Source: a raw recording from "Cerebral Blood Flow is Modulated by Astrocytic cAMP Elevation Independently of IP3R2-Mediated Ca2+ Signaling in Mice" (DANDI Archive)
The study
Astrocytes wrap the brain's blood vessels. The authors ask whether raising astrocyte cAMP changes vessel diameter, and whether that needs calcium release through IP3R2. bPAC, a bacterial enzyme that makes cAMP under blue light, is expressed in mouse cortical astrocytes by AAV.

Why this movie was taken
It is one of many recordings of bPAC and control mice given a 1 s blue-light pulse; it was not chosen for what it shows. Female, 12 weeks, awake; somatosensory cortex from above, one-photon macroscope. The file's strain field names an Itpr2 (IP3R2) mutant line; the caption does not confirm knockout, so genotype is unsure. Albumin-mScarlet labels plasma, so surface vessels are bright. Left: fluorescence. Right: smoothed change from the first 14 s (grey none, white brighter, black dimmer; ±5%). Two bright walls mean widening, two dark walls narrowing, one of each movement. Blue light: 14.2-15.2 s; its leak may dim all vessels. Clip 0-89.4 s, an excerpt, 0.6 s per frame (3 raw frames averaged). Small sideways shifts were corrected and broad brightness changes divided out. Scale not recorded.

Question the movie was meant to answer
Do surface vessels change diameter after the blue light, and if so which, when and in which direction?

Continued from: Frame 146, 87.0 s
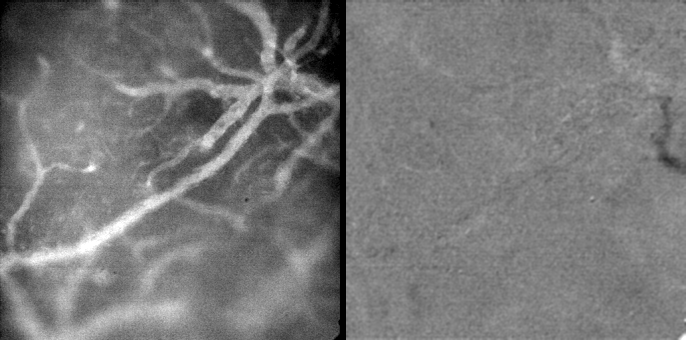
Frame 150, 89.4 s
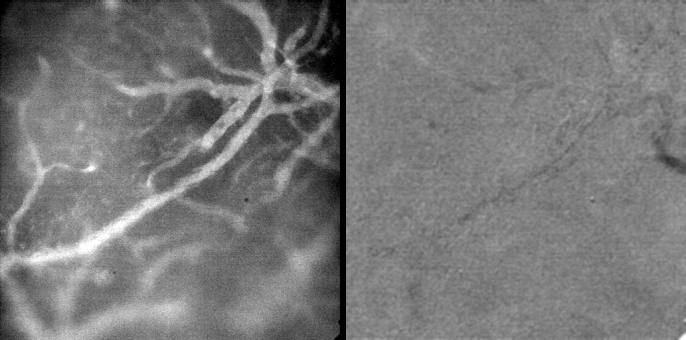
The trunk narrows briefly again, probably as arterial smooth muscle raises its tone, with some brain shift mixed in. From resting calibre at 87.6 s, the wall facing its neighbour darkens at 88.2 s; by 88.8 s that line is strong, the other wall darkens more faintly, and the side branch and curved hub branch dim too, with the trunk about 7% narrower than rest. At 89.4 s both walls are fainter and about half of that narrowing remains.

The kinked path beyond the hub recovers in its upper arm but stays dark in its lower one. It stayed dark while the trunk returned to rest at 87.6 s, which fits packed red cells clearing slowly and unevenly better than vessel tone alone.

At 75 s after light onset, the trunk is back at or just below resting calibre. Its response was a slow dilation, wider than rest in every frame from 31 to 53 s and about 8% on average, weaker until about 75 s, with brief swings on top that peaked at 38 and 49 s. Astrocytic cAMP could have caused the slow part and enlarged the swings; with only 14 s of baseline and no control within this recording, a long arousal response or vasomotion is not excluded, and the role of IP3R2 stays open.

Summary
Pial arteries set blood supply through smooth-muscle tone, while veins mostly follow passively. Astrocytes, unseen here, could alter that tone once blue light (14.2-15.2 s) makes bPAC raise their cAMP. Before the light, the trunk, probably an artery, stayed within about 5% of its resting width, with one clear brief narrowing at 8.4 s. It widened by about 10% for one frame at 15.6 s, perhaps a flash or arousal response. It narrowed by about 9% at 19.8 s and widened briefly at 22.8 and 27.6 s. From 31 to 53 s it was wider than rest in every frame, by about 8% on average, with peaks of nearly 20% at 37.8 and 49.2 s. The average gain then fell to about 4-5% until 75 s and to zero by the end, and the trunk swung both ways: narrow at 55.2, 79.2, 86.4 and 88.8 s, wide at 58.2, 65.4, 71.4 and 80.4-82.8 s. The side branch, forked vessel and hub branches joined these changes, which fits connected arteries acting together. The neighbouring vessel, probably a vein, did not swing with them but widened slowly by 3-5% from about 30 s and stayed wider. Brain shifts probably sharpened some fast steps; the neighbour's edges kept their sharpness, so focus changes explain little.

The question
Yes for diameter; the cause is not settled. The trunk and its connected branches widen after the light, as paired bright walls show at 37.2-37.8 and 48.6-49.2 s, and nothing before the light matches their size or duration. The dilation is slow and transient: it sets in about 17 s after light onset, is strongest 23-35 s after it and is over by about 60 s. Brief narrowings occur too, but they are seen before the light as well. In another recording from this mouse, several vessels widened over the same period, whereas measured vessels in two control mice averaged within about 1% of rest between 31 and 53 s. That favours an effect of bPAC. However, two other bPAC mice showed no such lasting change in the vessels measured, and a control mouse's arteries widened for 2-3 s just after the flash, so the earliest flicker needs no bPAC. Arousal was not recorded, and the uncertain genotype leaves IP3R2's role open.

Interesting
1. The trunk's response has two parts: a slow dilation and swings every 3-10 s, often near 6 s. The swings also exist before the light, at about half the size. Astrocytic cAMP might lower average tone and enlarge swings already present. The delay may reflect steps downstream of cAMP: in neurons, cAMP-driven current after bPAC halves in about 10 s (PMC8522238). Confidence is moderate for the two parts, low to moderate for the cause. Minutes of baseline, repeated pulses, light-only controls, and pupil and movement tracking would test this.

2. The neighbouring vessel fills slowly and stays filled while the trunk swings, and its wall facing the trunk tends to move opposite to the trunk's width. A vein may fill passively after arterial dilation and yield locally to the artery beside it. Confidence is moderate for the slow filling, low for the pressing. Flow direction would identify the vessels, and two-photon line scans of both would give their timing.

3. The thin vessel at the hub tends to brighten and the kinked path beyond it to dim when the trunk is narrow (19.8, 26.4, 55.2, 86.4 s). At 85.8-89.4 s the path stayed dark after the trunk recovered. Lower arterial inflow may redistribute plasma and red cells among small connected vessels. Confidence is moderate for the link, low for its cause. Imaging labelled red cells at high speed would separate altered flow from narrowing.

